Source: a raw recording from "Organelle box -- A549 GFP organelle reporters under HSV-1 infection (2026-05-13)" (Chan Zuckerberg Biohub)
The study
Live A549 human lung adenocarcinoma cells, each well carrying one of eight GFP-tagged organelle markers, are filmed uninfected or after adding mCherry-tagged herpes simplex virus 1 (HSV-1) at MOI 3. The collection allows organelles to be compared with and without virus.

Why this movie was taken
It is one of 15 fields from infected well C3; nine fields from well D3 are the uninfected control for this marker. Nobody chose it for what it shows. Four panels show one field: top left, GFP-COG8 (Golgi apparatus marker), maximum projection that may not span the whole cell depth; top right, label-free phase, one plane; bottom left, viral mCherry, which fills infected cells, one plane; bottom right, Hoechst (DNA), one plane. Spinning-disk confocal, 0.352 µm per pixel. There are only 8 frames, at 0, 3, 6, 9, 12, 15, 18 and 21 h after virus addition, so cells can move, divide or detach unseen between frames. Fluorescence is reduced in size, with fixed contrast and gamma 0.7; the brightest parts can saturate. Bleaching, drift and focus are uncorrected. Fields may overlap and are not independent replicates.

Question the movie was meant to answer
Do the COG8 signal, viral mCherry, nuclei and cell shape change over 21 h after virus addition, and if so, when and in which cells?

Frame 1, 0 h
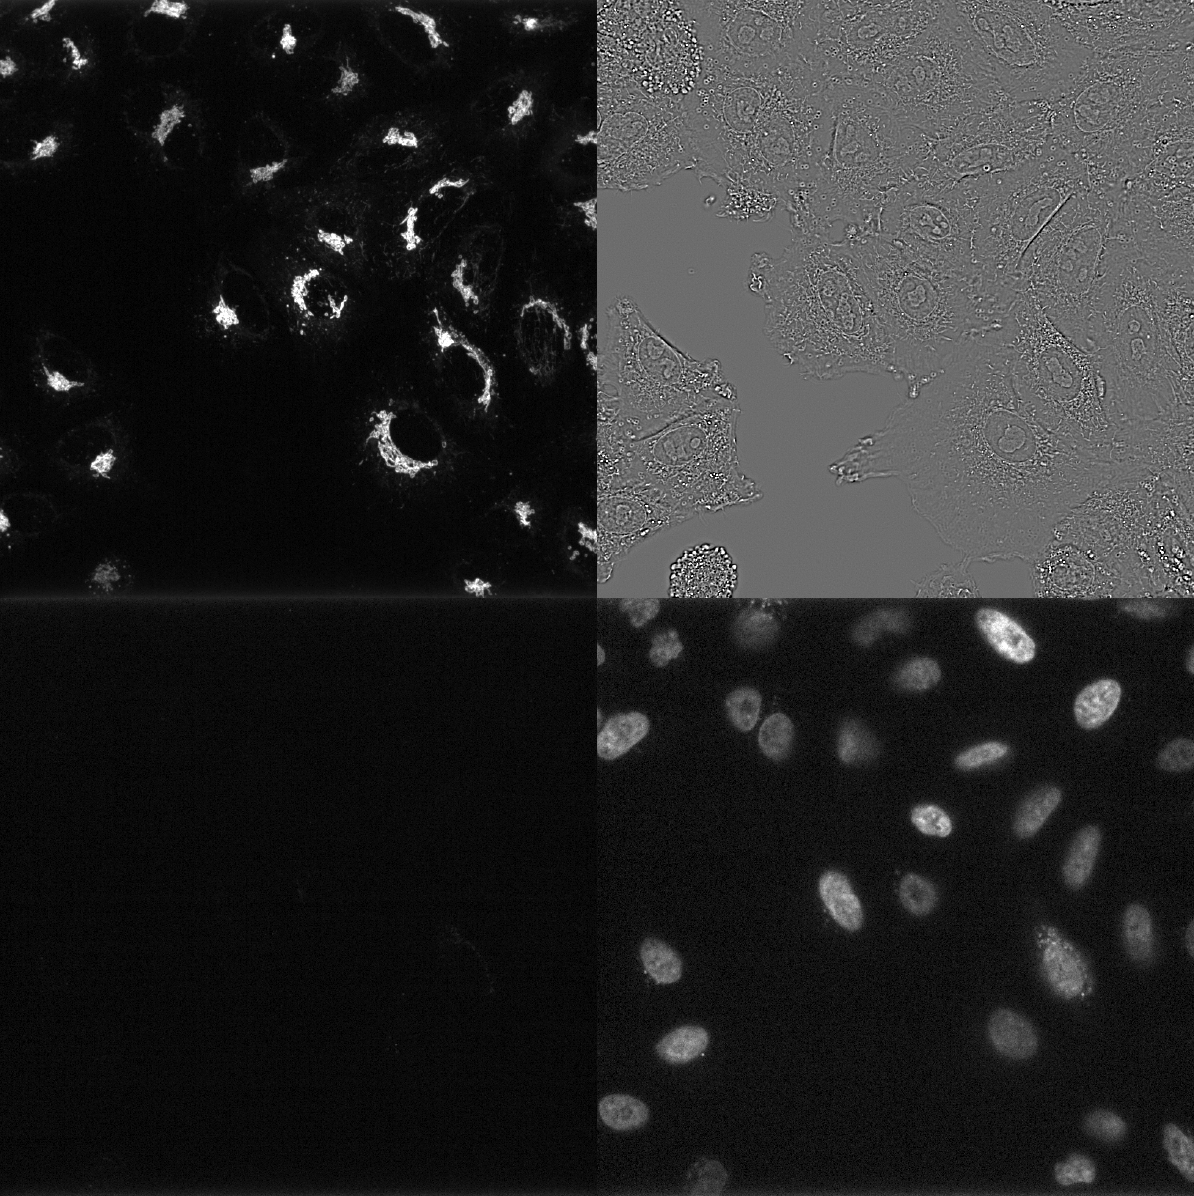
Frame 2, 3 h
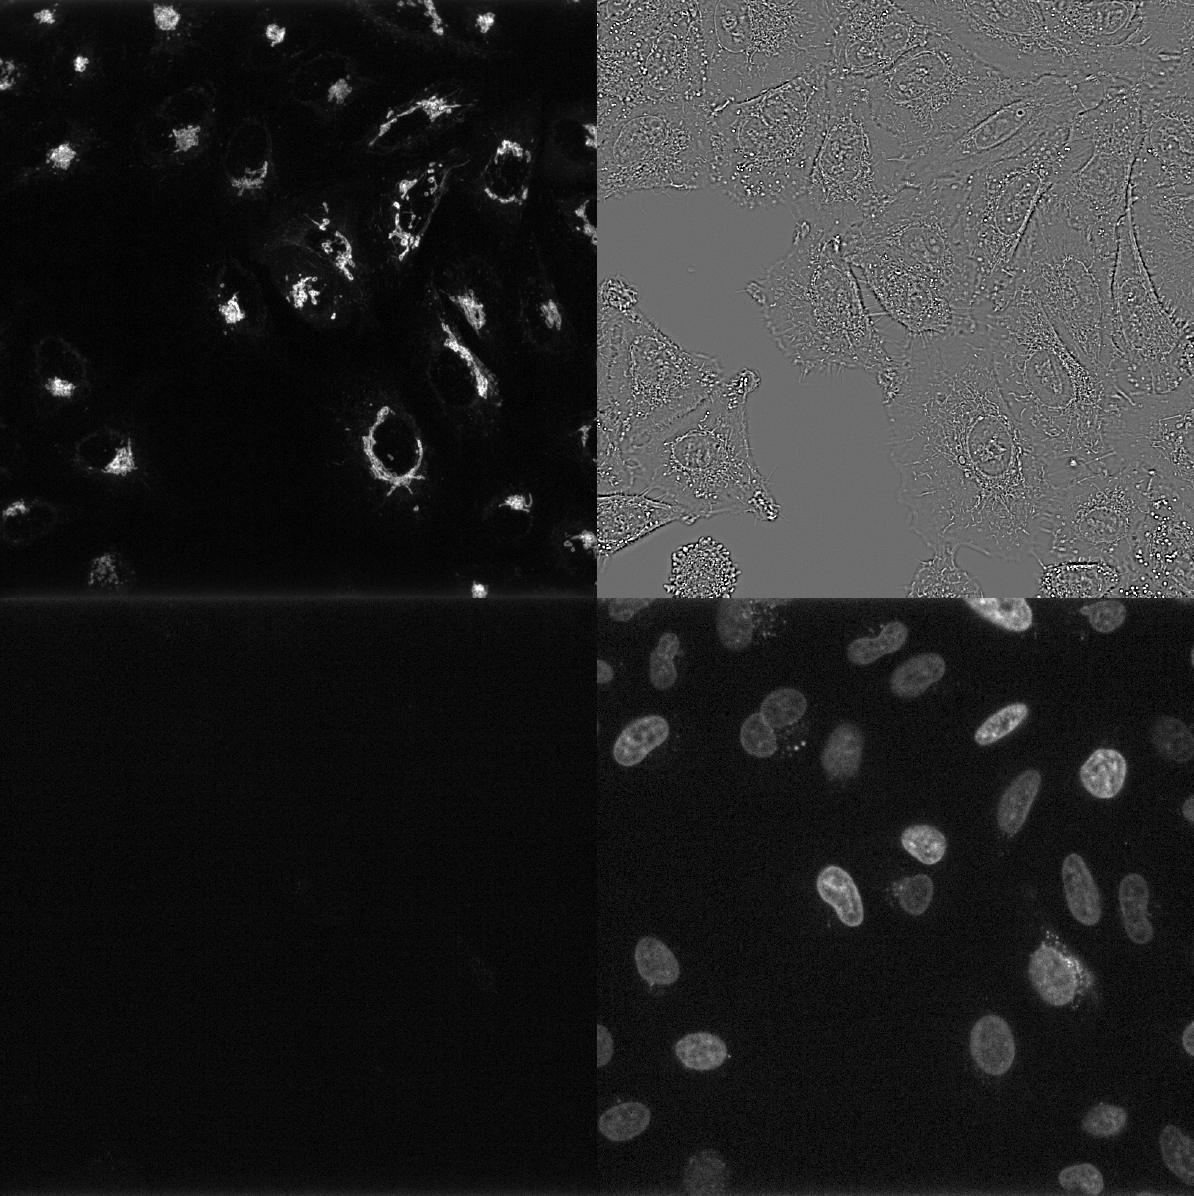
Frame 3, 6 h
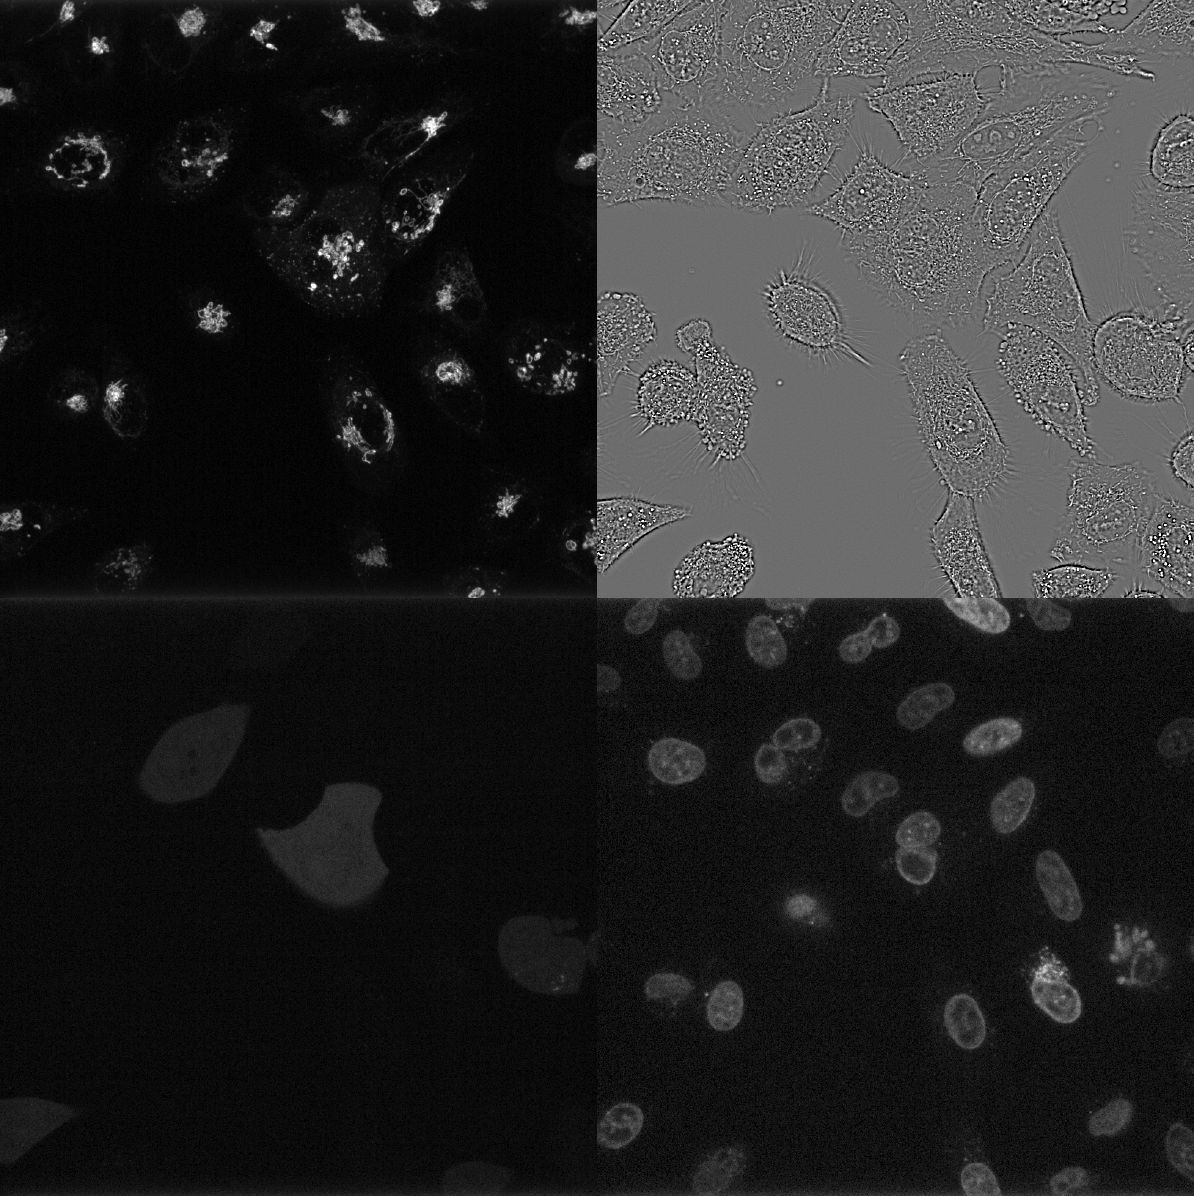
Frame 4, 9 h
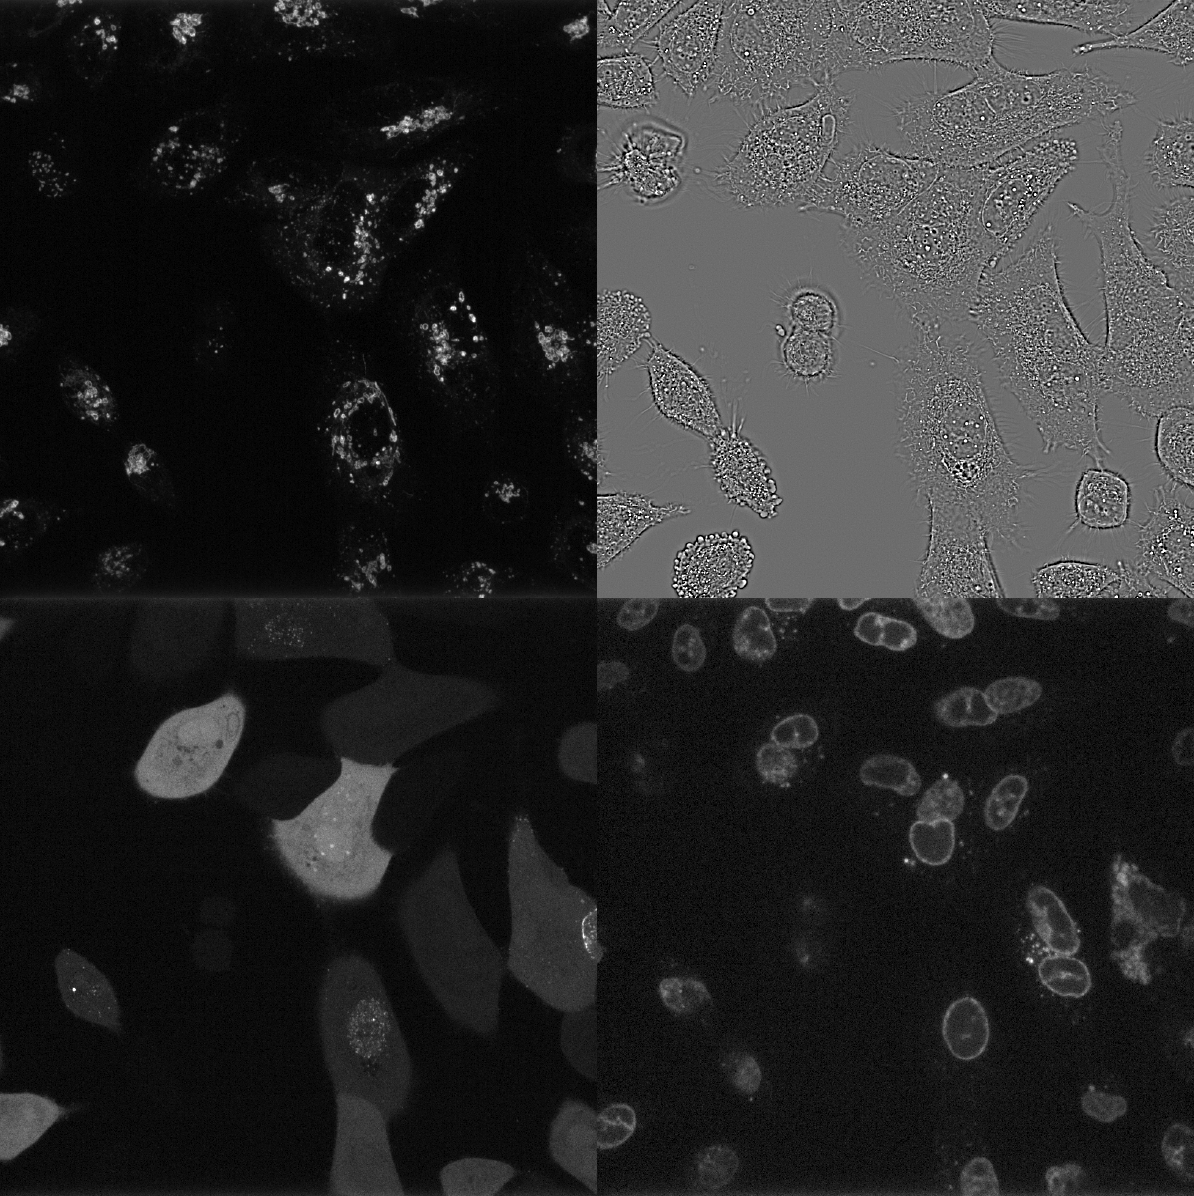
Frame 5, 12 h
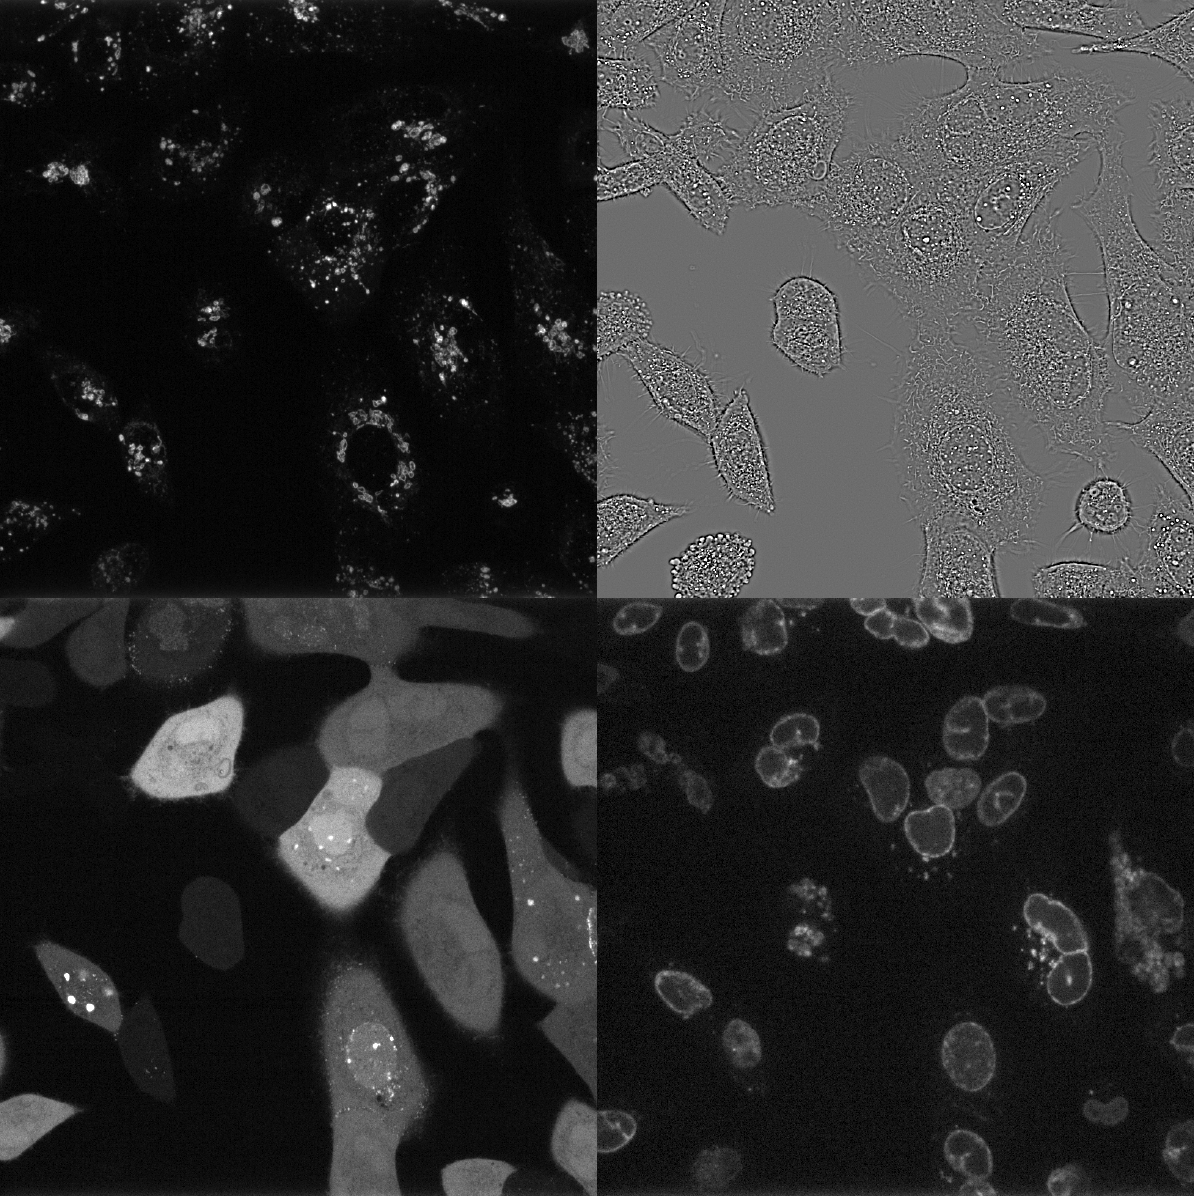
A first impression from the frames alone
Sheet-wide contraction before most cells show viral reporter, with partial recovery. Seen: at 6 h cells across the field pull in and leave fine fibres, and bare area rises from about 17% to 30%. Only a handful of cells are mCherry positive, and negative cells contract too. The small rounded positive cell later respreads. The notes record that two other infected fields also opened while uninfected fields kept closing. Known: entry and immediate-early activity can precede reporter signal. Inference: contraction is triggered by virus contact, entry or very early gene products acting on adhesion or actomyosin, or by a soluble signal from the inoculum or infected neighbours. Its partial reversal makes simple cytopathic decline less likely.

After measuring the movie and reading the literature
Infected lung cells contract before virus signal shows
In four of four filmed areas of one herpes-infected well, gaps between lung cells widened 3 to 9 hours after virus was added, in part around cells not yet showing the virus's red signal, while two of two areas of one uninfected well kept closing.

The tests that would settle cause (inactivated virus, mock inoculum, entry block, replicate wells) do not exist in this dataset. What follows is one infected well against one uninfected well.

Seen: A549 cells sit flat around a gap at 0-3 h; by 6 h many are narrowed and trail retraction fibres. Bare area goes from 15.7 to 26.6%, with 13.0% of the field newly opened and 2.0% closed. Four of four infected fields open, one mainly at 6-9 h; two of two uninfected fields close to about 1% or less by 15 h. Phase is a single plane, so projection cannot have made this, and the same measure runs in opposite directions in the two wells. Area per counted nucleus does not separate the arms, because control cells multiply and the counts are noisy.

Contraction precedes detectable mCherry around many cells. No nucleus of 86 is positive at 3 h, and 48 of 80 are at background at 6 h. Bare ground rose clearly around about 25 of 38 tracked negative nuclei, and did not around about 13; in controls it rose around 2% of 41. That is a neighbourhood measure. Two individual cells show their own retraction before reporter and later respreading. A dim or out-of-plane reporter could be missed.

Negative does not mean uninfected: 24 of 30 negative nuclei followed to 9 h had become positive. DNA in negative nuclei had shifted slightly to the rim (p=0.014, focus-sensitive). I therefore favour early retraction in infected cells whose reporter lags; viral gene expression and actin are inference. Against it, opening is unrelated to reporter level or DNA-rim change, and is if anything larger near negative nuclei. One cell rounds at least 6 h before its reporter without an obvious DNA rim, and infected fields already fail to close by 3 h. Entry, soluble signals and handling therefore stay open. A true bystander cannot be identified: late haze inflates my positive counts, though with a stricter cut all measured nuclei are positive from 15 h.

Recovery is modest: three of four fields regain 3-5 points, one none. The small round cell of 6 h probably underwent aberrant mitosis. Partial respreading argues against simple steady decline but does not prove a programme.

Nearest known is the HSV-1 rise of F-actin at 6 h and fall by 12 h through US3 (PMC13431605). Vaccinia contracts cells early and lets them respread (PMC5425256), and HSV-1 rounding is classical (PMC10317221). What remains new is the 3-9 h opening and its order relative to the detectable reporter.

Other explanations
(1) Contact, entry or incoming virion proteins, without new viral genes. For: infected fields fail to close by 3 h (-1.3, 0, +3.5, +3.2 points; controls -12, -5), C3_9 already opened 7.1% at 0-3 h, and no correlation with reporter. Against: most opening is at 3-9 h. About 15%. (2) Soluble or mechanical signal from inoculum or infected neighbours. For: opening is at least as large near negative nuclei; cell C. Against: most negative cells later report; but this does not exclude it. About 13%. (3) Well, medium or handling difference. For: one well each, mock treatment unknown. Against: onset delayed, and infected-type nuclei accompany it. About 10%. (4) Less proliferation (nuclei 20 to 45 and 30 to 55 in controls) helps explain failure to close, not 6-13% newly opened per 3 h. (5) Imaging artefact under 2%. Phase and mCherry are single planes, not projections, so projection cannot create the gap; but thin lamellae can be scored bare, and dim or out-of-plane mCherry, gamma, downsizing and the fixed black point can make a cell falsely negative. 'Before reporter' means only before detection here, at 3 h sampling.

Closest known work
Nearest: PMC13431605 (opened): HSV-1 raises F-actin 47% at 6 hpi and lowers it 46% at 12 hpi, US3-dependent, N2A cells; same timing, but no cell area, live shape or reporter order. PMC6249643 (opened): label-free HSV-1-GFP in HeLa, cytopathic effect from 8-10 h, sampled at 0 then 8 h. PMC5425256 (opened): vaccinia F11/RhoC contraction peaking near 3 h 40 min, then respreading; different virus. PMC10317221 (opened): rounding is classical HSV-1 effect, ascribed to late proteins in fibroblasts. PMC10385634 (opened): ICP4, Rap1b and cofilin remodel actin; no contraction-respreading in the passages read. PMC6570482 (opened): variable onset of ICP4 between cells. Left as new: only the 3-9 h gap opening and its order relative to a detectable reporter in A549.

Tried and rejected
True-bystander test: not possible. My count of 0 of 76 nuclei at or below 11.5 from 12 h overstates positivity, because haze raises the late background (5th percentile 10.3-12.7), 2 of 76 are at or below 12, and cell C is still negative by eye at 12 h. With the stricter cut of 13, all measured nuclei are positive from 15 h, but edge cells are excluded: an already blebbed cell at the bottom left, visible at 0 h, shows weak signal only at 21 h. Area per nucleus did not separate the arms. Local opening did not correlate with reporter or DNA-rim change. Field overlap: correlations 0.57-0.77 in all pairs, including infected/control pairs that cannot overlap, against 1.0 for a known shift; none detected. Cell A rejected as respreading evidence.

